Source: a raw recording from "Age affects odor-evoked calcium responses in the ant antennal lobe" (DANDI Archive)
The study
The authors image odour-evoked calcium signals in the antennal lobe of living clonal raider ants (Ooceraea biroi) about two weeks old (nurse-like) or two months old (forager-like), given general odorants, alarm pheromones or paraffin oil solvent.

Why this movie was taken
It is one of many recordings made across ages, odours and two concentrations (3% and 48%). This worker is 15 days old and gets 3% 3-hexanone, a general odorant, triggered from 2.4 to 7.4 s. GCaMP6s in Orco-positive olfactory sensory neurons reports calcium in their axons in the glomeruli. Right antennal lobe, two-photon; up is lateral, right anterior. Top row: mean of 4 planes 25-70 µm deep; bottom row: mean of 4 planes 85-130 µm deep. Left: fluorescence, with contrast set separately per row. Right: dF/F against the first 3 volumes (dark grey no change, brighter a rise, black a fall). There are 40 volumes, 1.21 s apart, from 0 to 47.18 s; 0.385 µm per pixel. Planes are aligned in x and y only, so depth movement can cause flicker, mottling or lobe-wide changes; bleaching is uncorrected. Glomeruli outside these planes are missed. It was not chosen for what it shows and may be uneventful.

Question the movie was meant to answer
Does fluorescence change in any part of the lobe around the odour pulse, where and when, and can it be told apart from movement or bleaching?

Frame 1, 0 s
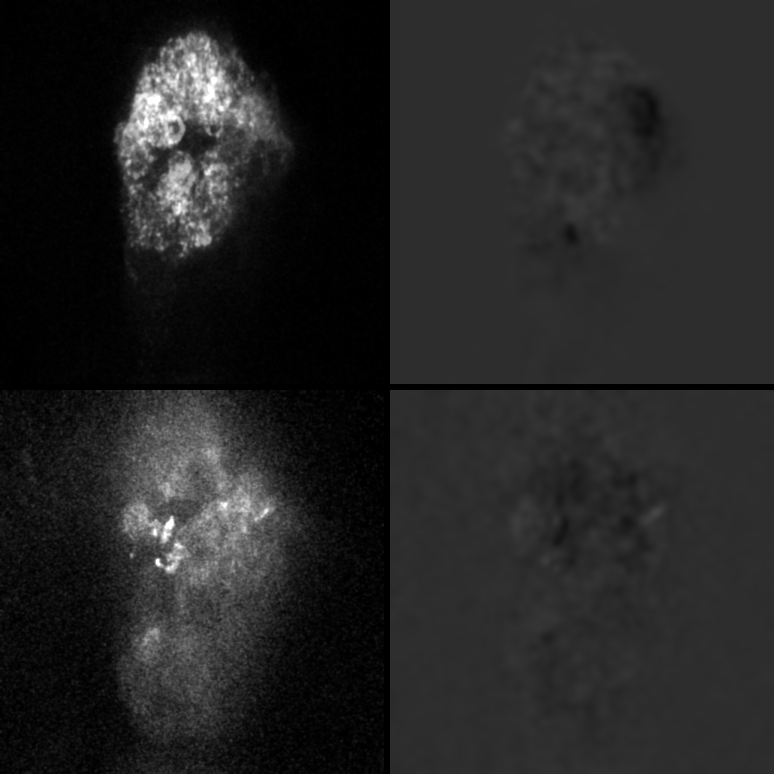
At rest, the olfactory sensory neurons of this 15-day-old worker already show their layout through baseline GCaMP6s. Their cell bodies sit in the antenna, and their axons run along the antennal nerve into the lobe and end in glomeruli. In insects generally, neurons sharing a receptor converge on the same glomerulus, and clonal raider ants have about 500. Orco is the co-receptor that forms the odour-gated cation channel with each tuned receptor. Binding depolarises the neuron, spikes reach the terminals, and calcium enters and brightens GCaMP6s as transmitter is released onto projection and local neurons. From 2.4 s, 3% 3-hexanone will test which glomeruli receive such input.

Superficially, terminals pack a granular neuropil, one glomerulus showing as a ring, around a dim core that probably holds few labelled axons. Deeper tissue is hazier, with a few very bright clumps that could be axon bundles or autofluorescent material.

No odour has arrived, and most of the lobe is near baseline. The anterolateral edge of the superficial neuropil and a small medial spot are below it. Because this volume is part of its own baseline, they must be brighter on average in the next two volumes, through spontaneous activity or tissue settling in depth. The adjacent light and dark streaks deeper down favour slight movement there.

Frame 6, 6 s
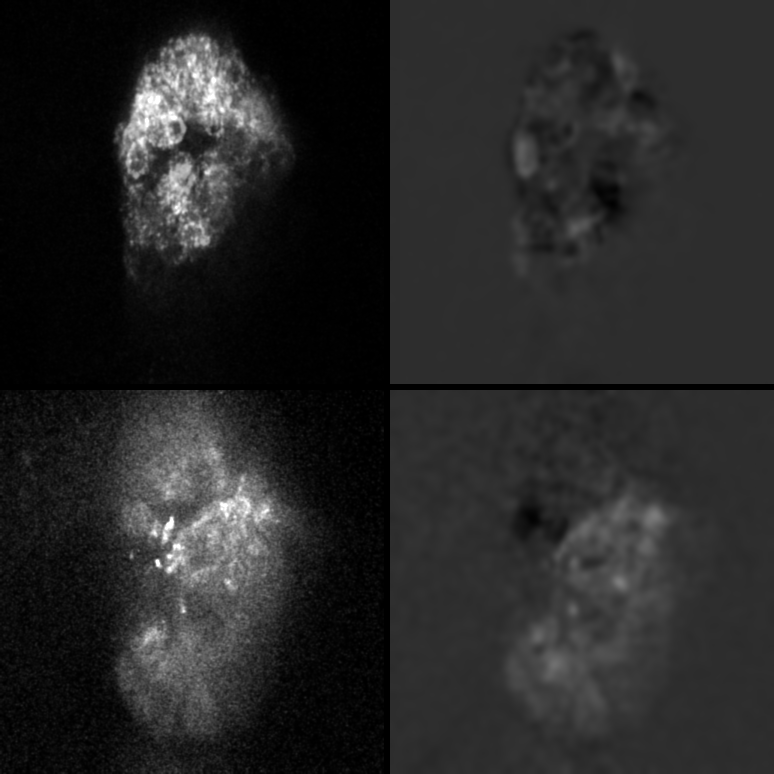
Odour-driven input is probably reaching the lobe now, 3.6 s into the 3-hexanone trigger. One glomerulus on the posterior edge of the superficial neuropil gains about 17% in the single volume at 5 s and reaches about 20% at 6 s, while lateral superficial glomeruli stay at baseline. Its oval shell brightens in place, as receptor-specific axons sharing one glomerulus would if Orco channels were driving calcium into them. The same shell steps up at the same time in another 3-hexanone trial of this ant, but not when she receives an alarm pheromone. It also becomes crisper, and a neighbouring anteromedial patch fades, so a small depth shift may contribute.

Deeper, anterior neuropil rises by about 24% and medial neuropil by about 41% at 6 s. Both rises recur in the other 3-hexanone trial, so broad recruitment of receptor types is likely, with some shift in depth possible. A deep posterior patch dims from 4 s to about 20% below baseline. It does so under alarm pheromone too, so this loss is not specific to the odour and could be displacement or inhibition.

The anterolateral edge brightened at 2.4 s, too early to credit to odour, then fell back by 4 s, which supports the earlier suspicion of unstable baseline there. Persistence and decay after 7.4 s will test these rises.

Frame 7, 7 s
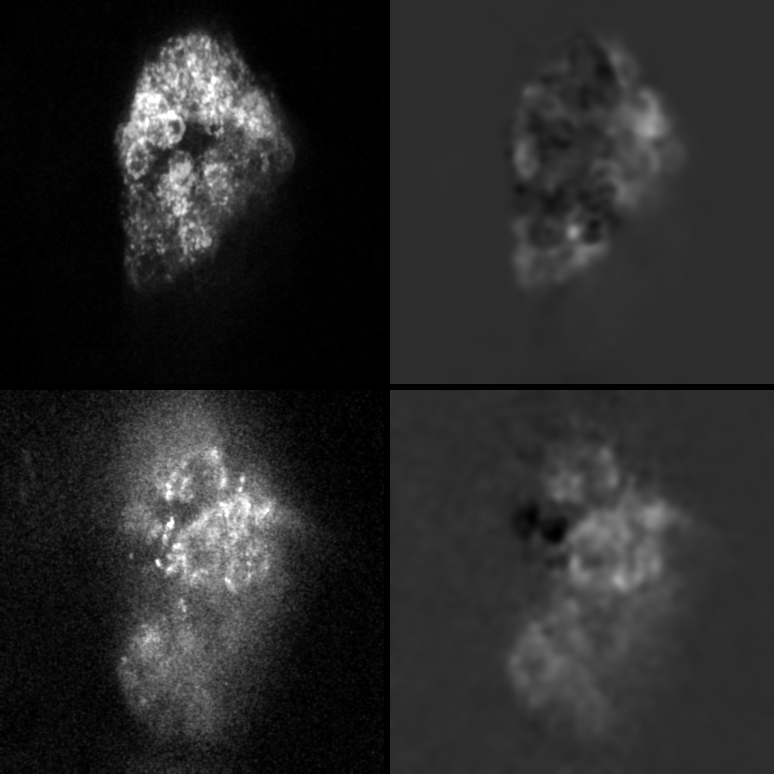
Two processes probably overlap just as the 3-hexanone trigger ends: odour-driven calcium is still building in the sensory terminals, and the lobe is also shifting in depth. The deep anterior and medial neuropil reach their highest signal so far, about 44% and 51% above baseline, continuing the climb begun during the pulse. The anterior group gains brightness with only a slight gain in fine detail, which fits calcium entry better than a pure change of plane. The posterior-edge glomerulus also keeps rising, to about 25%.

Movement shows elsewhere. A deep lateral cluster abruptly appears as crisp, beaded rings, while the posterior patch stays below baseline. Such rings fit sensory terminals lining the glomerular shell; in hornets, stained sensory axons clasp and penetrate the outer rim of each glomerulus [PMC5469875]. Superficially, terminals along the anterior edge brighten by more than half, the anteromedial patch recovers from its dip and the medial tip of the neuropil comes further into view. Calcium entry alone would brighten existing terminals, not extend the visible tissue. Muscle contraction or haemolymph pumping could move the brain this way, though neither is visible. The sharp anterior-edge rise may therefore mix both causes.

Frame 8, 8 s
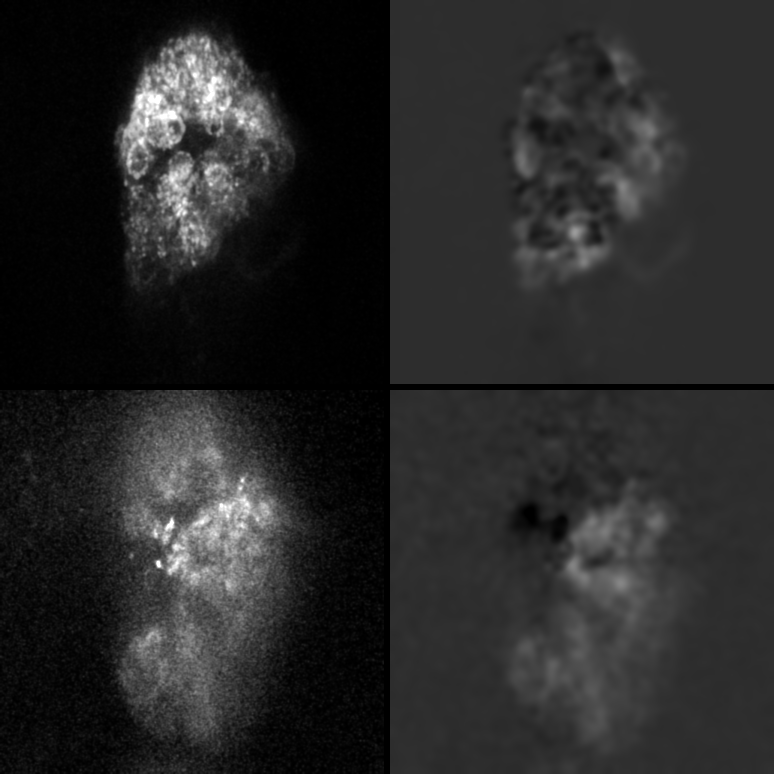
Odour-driven signal and movement begin to separate about 1 s after the 3-hexanone trigger ended. Deep down, the lateral glomeruli lose their beaded terminal rings and their GCaMP6s rise together within one volume, from about 18% above baseline to slightly below. Odour offset could lower terminal calcium, but would not by itself blur their anatomy so abruptly, so the rings more probably left the sampled planes. The anterior and medial neuropil beside them instead stay raised, at about 26% and 34%, with a dip opening inside the anterior group. A rise that outlasts its neighbours' change of plane favours real, fading input from the antenna. The posterior patch remains low.

Superficially, the anterior hotspot weakens while terminals at the anteromedial margin brighten, and a faint curved outline appears beyond that margin, as if deeper or tilted tissue were entering view. The posterior-edge glomerulus peaks at about 32%, unaffected by these opposing changes. Delayed odour clearance or slow GCaMP6s decay could keep it climbing past the end of the trigger; a held displacement is still possible.

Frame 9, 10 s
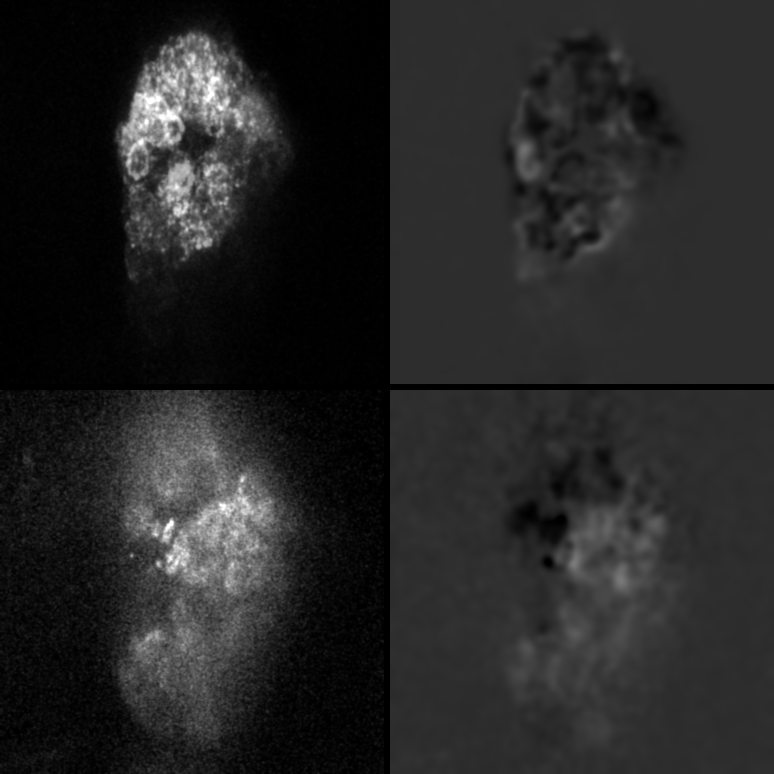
Sensory terminals deep in the lobe probably still carry a fading odour response about 2 s after the trigger, while the superficial tissue moves back or tilts in depth. The deep anterior group stays about 22% above baseline and its internal dip fills; the medial neuropil stays about 24% above. Both fall gradually, as terminal calcium and GCaMP6s would after input wanes.

Superficially, by contrast, the anterior edge swings from about 30% above to 13% below baseline in one volume. Its small glomerular rings and the faint outline beyond the margin vanish with it, and the medial tip retreats. Falling calcium would dim these terminals, but it would not redraw the tissue boundary. The large ringed glomerulus near the posterior edge narrows by only about 5%, so the displacement there is small.

The posterior-edge glomerulus stays about 26% above baseline while those neighbours reverse, so it does not share their movement. Its brightest part is now one side of the shell, which tilt could also produce. Deep lateral tissue falls below baseline and the posterior deficit persists, so some displacement affects the deep planes as well.

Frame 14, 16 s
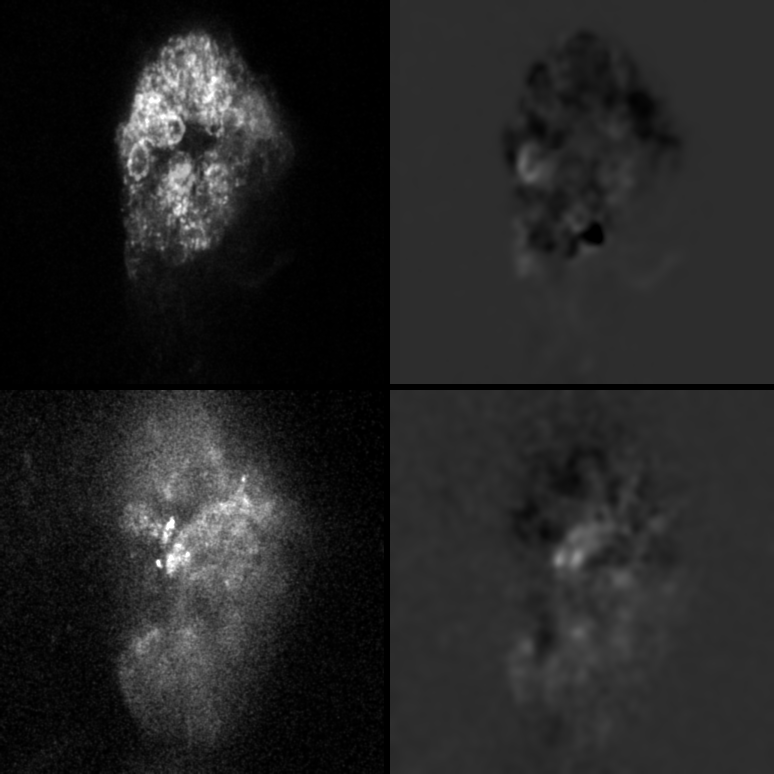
The sensory response to 3-hexanone probably winds down in the deep lobe while superficial tissue keeps rocking. By 16 s the deep anterior group has dropped to about 5% above baseline, its broad rise contracted to a streak beside the bright clumps, and the medial neuropil holds about 14%. This decline takes several seconds, unlike the one-volume reversals at the surface. Lateral deep tissue stays low.

The posterior-edge glomerulus remains roughly 20-25% above baseline almost 9 s after the trigger, brightest as a crescent along its shell. Such persistence does not count against odour: in two other ants given 3% 3-hexanone, the strongest responding spots also stay raised beyond 15 s, probably because odour lingers or receptors keep firing. The one-sided shape leaves some repositioning possible.

Superficially, the anterior edge is below baseline until 12 s, rises above it at 13 s and falls again by 15 s. A deficit opens at the anteromedial margin at 12 s, and a smaller, sharper one sits farther medially at 16 s, as the faint outline beyond that margin returns. With no odour pulse to drive these reversals, recurrent brain movement is likelier, perhaps muscular. Lateral superficial glomeruli, steady until about 8 s, have now lost about 10%.

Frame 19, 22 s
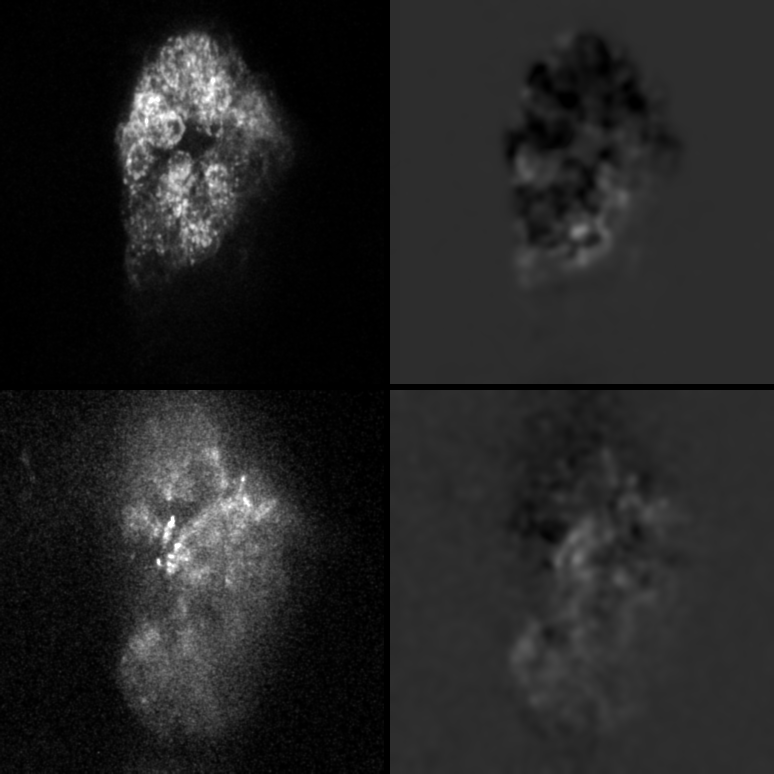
The lobe is probably rocking in depth, on top of what remains of the 3-hexanone response. At 16, 17 and 19 s the superficial anterior edge falls below baseline with small medial patches. At 18, 21 and 22 s the edge recovers, terminals along the anteromedial margin rise, and the faint outline seen beyond that margin at 16 s is gone. At 21 s fine anterior outlines deep in the lobe sharpen markedly, and a medial glomerular patch jumps to about 40% above baseline, then halves within one volume. A burst of firing could brighten terminals that briefly, but would not sharpen the anatomy and move the superficial margin with it. Its pattern also resembles the rise of 6-10 s only loosely, so the earlier rise was probably not just the same movement.

The posterior-edge glomerulus fades smoothly to about 11% above baseline, following none of these swings, as a slowly declining response would. A lasting displacement cannot be excluded.

Lateral superficial glomeruli fall smoothly to about 18% below baseline, with no real recovery at 18 s. Because they held steady until about 8 s, bleaching alone, which should be steepest at first, explains this poorly; lasting displacement or lower terminal calcium may add to it.

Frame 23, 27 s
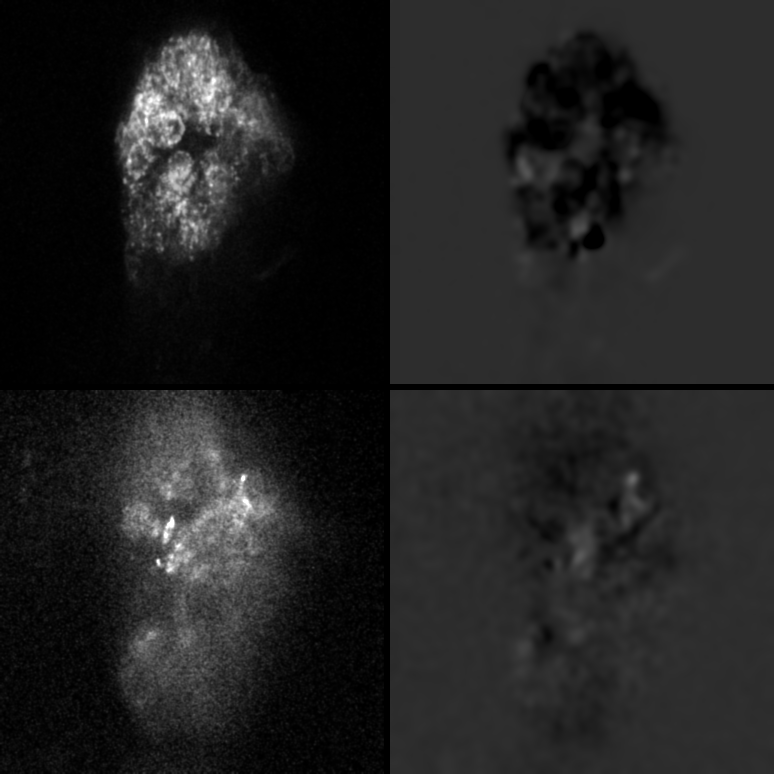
The lobe is probably still rocking in depth, about 20 s after the 3-hexanone trigger, with no sign of a new sensory response. Superficial terminals along the anteromedial margin lose their raised GCaMP6s signal by 23 s, and part of it returns at 24 s. At 27 s the anterior edge and a compact medial glomerular patch fall far below baseline, while a faint filament appears beyond the neuropil. Because 24 s mixes a low anterior edge with raised tissue beside it, graded tilt fits better than one shift of the whole lobe.

The posterior-edge glomerulus keeps a crescent of signal on its shell, declining slowly from about 14% to 8% above baseline. It neither drops nor rebounds with its neighbours, so its signal probably reflects something local to that glomerulus, such as lingering odour input, rather than this rocking.

Deeper, the broad medial rise fades to near baseline, and the anterior clumps show paired bright and dark streaks, as expected from tissue displacement. Lateral superficial glomeruli stay low throughout, so bleaching or lasting displacement may underlie the faster swings.

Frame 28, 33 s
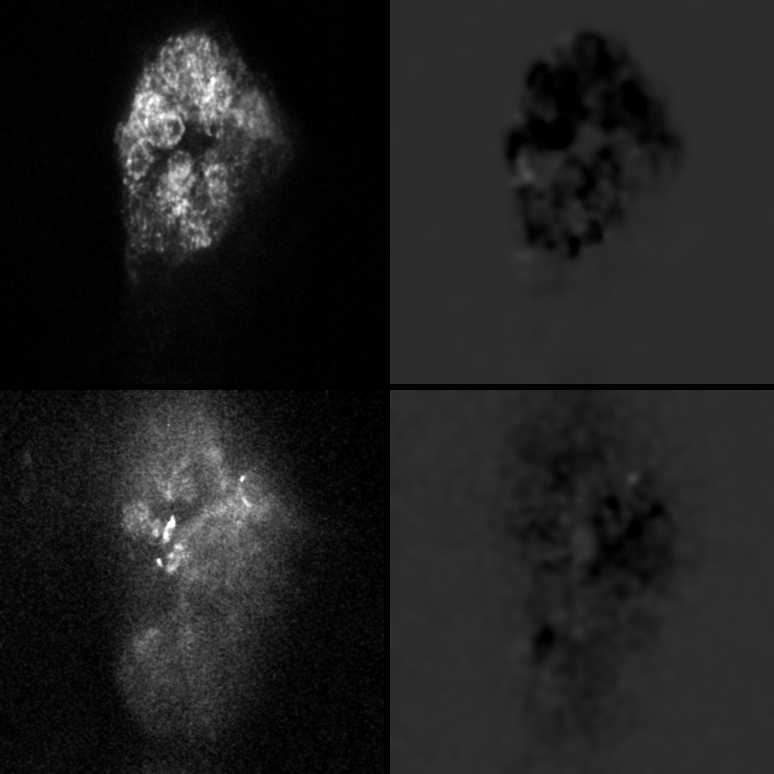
The lobe is probably still shifting in depth on top of a slow loss of signal, with no new odour response more than 20 s after the 3-hexanone trigger. Deep central and posteromedial tissue brightens modestly at 28 s, then fades. By 31 s the deep anterior group falls well below baseline and stays there at 33 s, while its fine structure softens into haze. Lower calcium could dim axon terminals, but the lost detail suggests this tissue has partly left the planes.

Superficially, the compact medial deficit disappears by 28 s. Terminals at the anteromedial margin brighten at 28 and 29 s but not at 30 or 33 s, so it is still rocking. Around the large ringed glomerulus, the deficit persists and spreads, as bleaching or lasting displacement could produce.

The posterior-edge glomerulus keeps fading slowly, from about 9% to 3% above baseline, while its neighbours lose much more; its crescent alone cannot tell lingering input from a lasting displacement. Beyond the neuropil, the curved filament of 27 s is replaced at 28 s by another lying farther medially, which then vanishes. They are probably separate thin processes or sheath passing through the planes as the lobe tilts.

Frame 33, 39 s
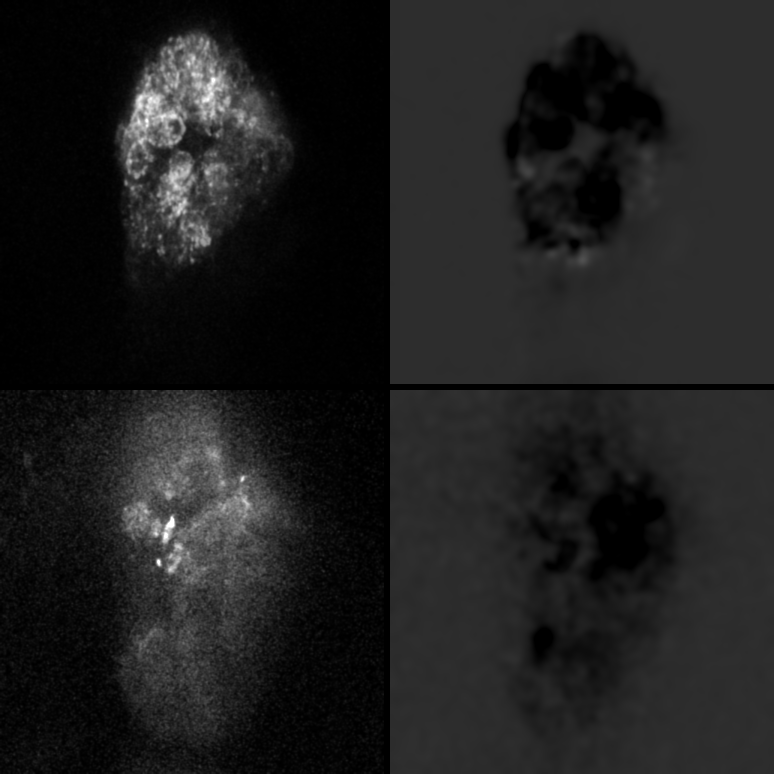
The lobe probably makes one brief, large shift in depth at 38 s and then moves back, some 30 s after the 3-hexanone trigger ended. The deep anterior group darkens to about 32% below baseline by 36 s, recovers to about 13% below at 38 s as its puncta sharpen, then falls to about 34% below at 39 s. Bleaching cannot reverse like this, so displacement must explain part of that deficit.

Superficially, terminals along the whole anteromedial margin brighten at 38 s, while the medial tip extends as a faint outlined sheet. One volume later the sheet is gone and a compact anteromedial patch is far below baseline. A burst of firing could raise GCaMP6s, but it would not extend the tissue. The deep pattern of this shift matches the brief swing at 21 s much better than the rise around the odour pulse. At 39 s a rounded outline appears at the anterior corner, probably another tilt.

Lateral superficial glomeruli stay low even at 38 s, so bleaching or lasting displacement remains likely there. The posterior-edge glomerulus does not change at 38 s, even though this is one of the largest shifts in the recording. It is now near or slightly below baseline but still well above its dimming neighbours.

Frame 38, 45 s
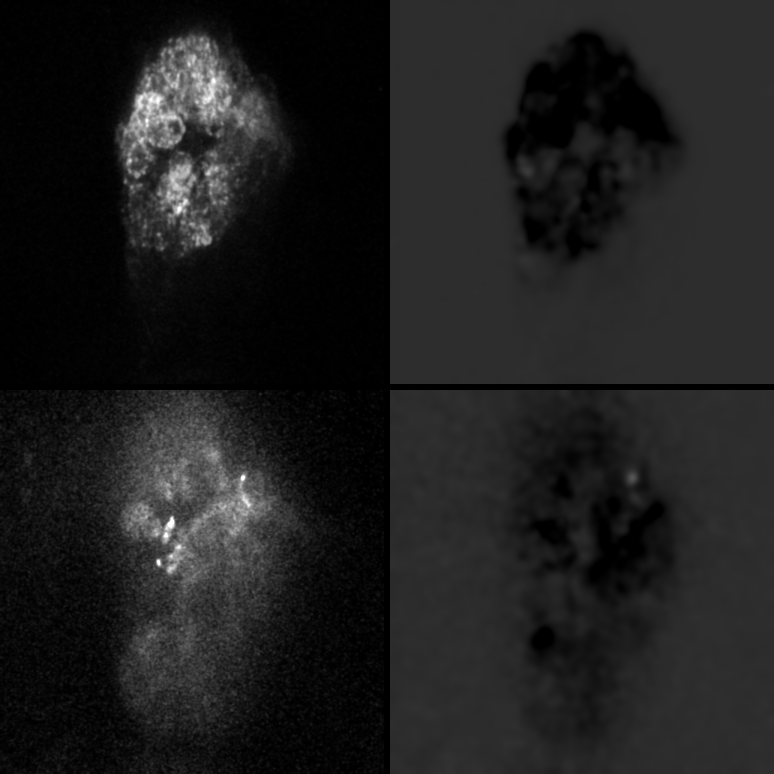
The lobe probably keeps tilting slightly in depth on top of a lasting loss of GCaMP6s signal, with no new odour response almost 38 s after the 3-hexanone trigger. The medial rim that was raised at 39 s falls to or below baseline by 40 s and, apart from a brief recovery at 41 s, stays there. The compact anteromedial deficit breaks into a mottle, and the anterior edge darkens into a broad wedge as its rounded outline softens. Neighbouring terminals trading sign within one volume fits tilt better than calcium decay.

Deeper, the anterior deficit shrinks at 41 s, deepens at 42 s and shrinks again by 45 s. At 41 s and more strongly at 45 s, a small anterolateral clump brightens as the deficit eases, as expected if both revisit a similar depth, though local firing is possible.

Lateral superficial glomeruli remain about a quarter below baseline through every swing, so bleaching or lasting displacement still fits. The posterior-edge glomerulus has sunk to a few percent below baseline, leaving a faint spot on its shell. It has lost far less than they have, so either some odour-evoked signal remains or a small displacement has lasted.

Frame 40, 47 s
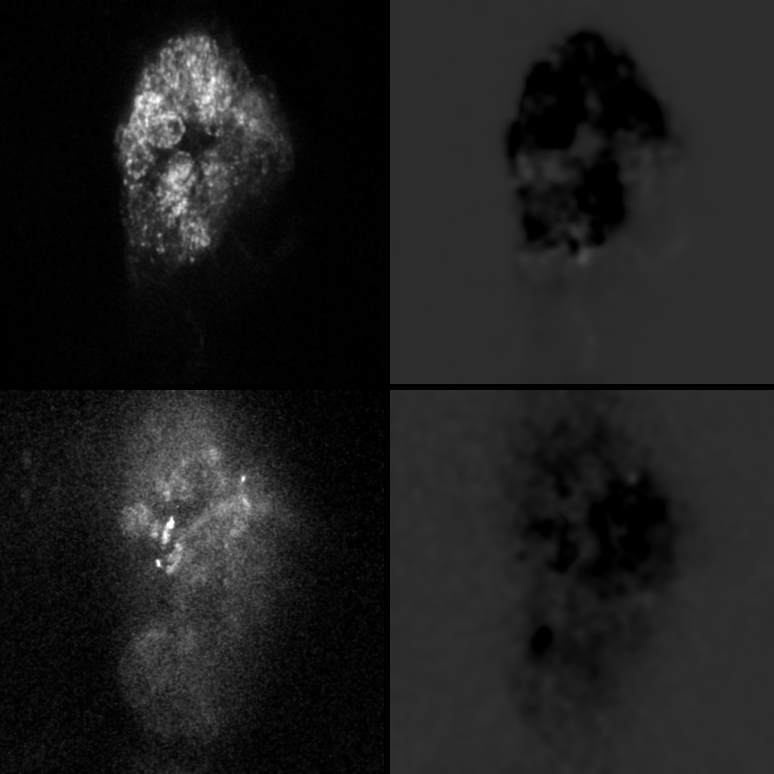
The lobe probably tilts once more as the recording ends, with no new odour response about 40 s after the 3-hexanone trigger. Superficial anteromedial terminals partly recover at 46 s, then form a compact patch far below baseline at 47 s, while a faint curved outline and a medial filament appear beyond the neuropil. Similar outlines accompanied medial losses at 16 and 27 s, which suggests that the lobe revisits a similar position and that these are attached sheath or fine processes.

Deeper, the anterolateral clump loses most of its raised signal as the anterior deficit spreads, again as if both share a displacement. Lateral superficial glomeruli stay low, consistent with bleaching or lasting displacement, and the posterior-edge glomerulus is near baseline.

Overall, sensory terminals probably did respond. The deep anterior and medial neuropil rose during the pulse, peaked as the trigger ended and declined over several seconds, in a pattern unlike the later swings and repeated in another trial of this ant. The posterior-edge glomerulus rose with them and ignored the swings, though its slow, incomplete return leaves lasting displacement possible. The surface edge rises remain mixed with movement, and glomeruli outside these planes could have been missed.

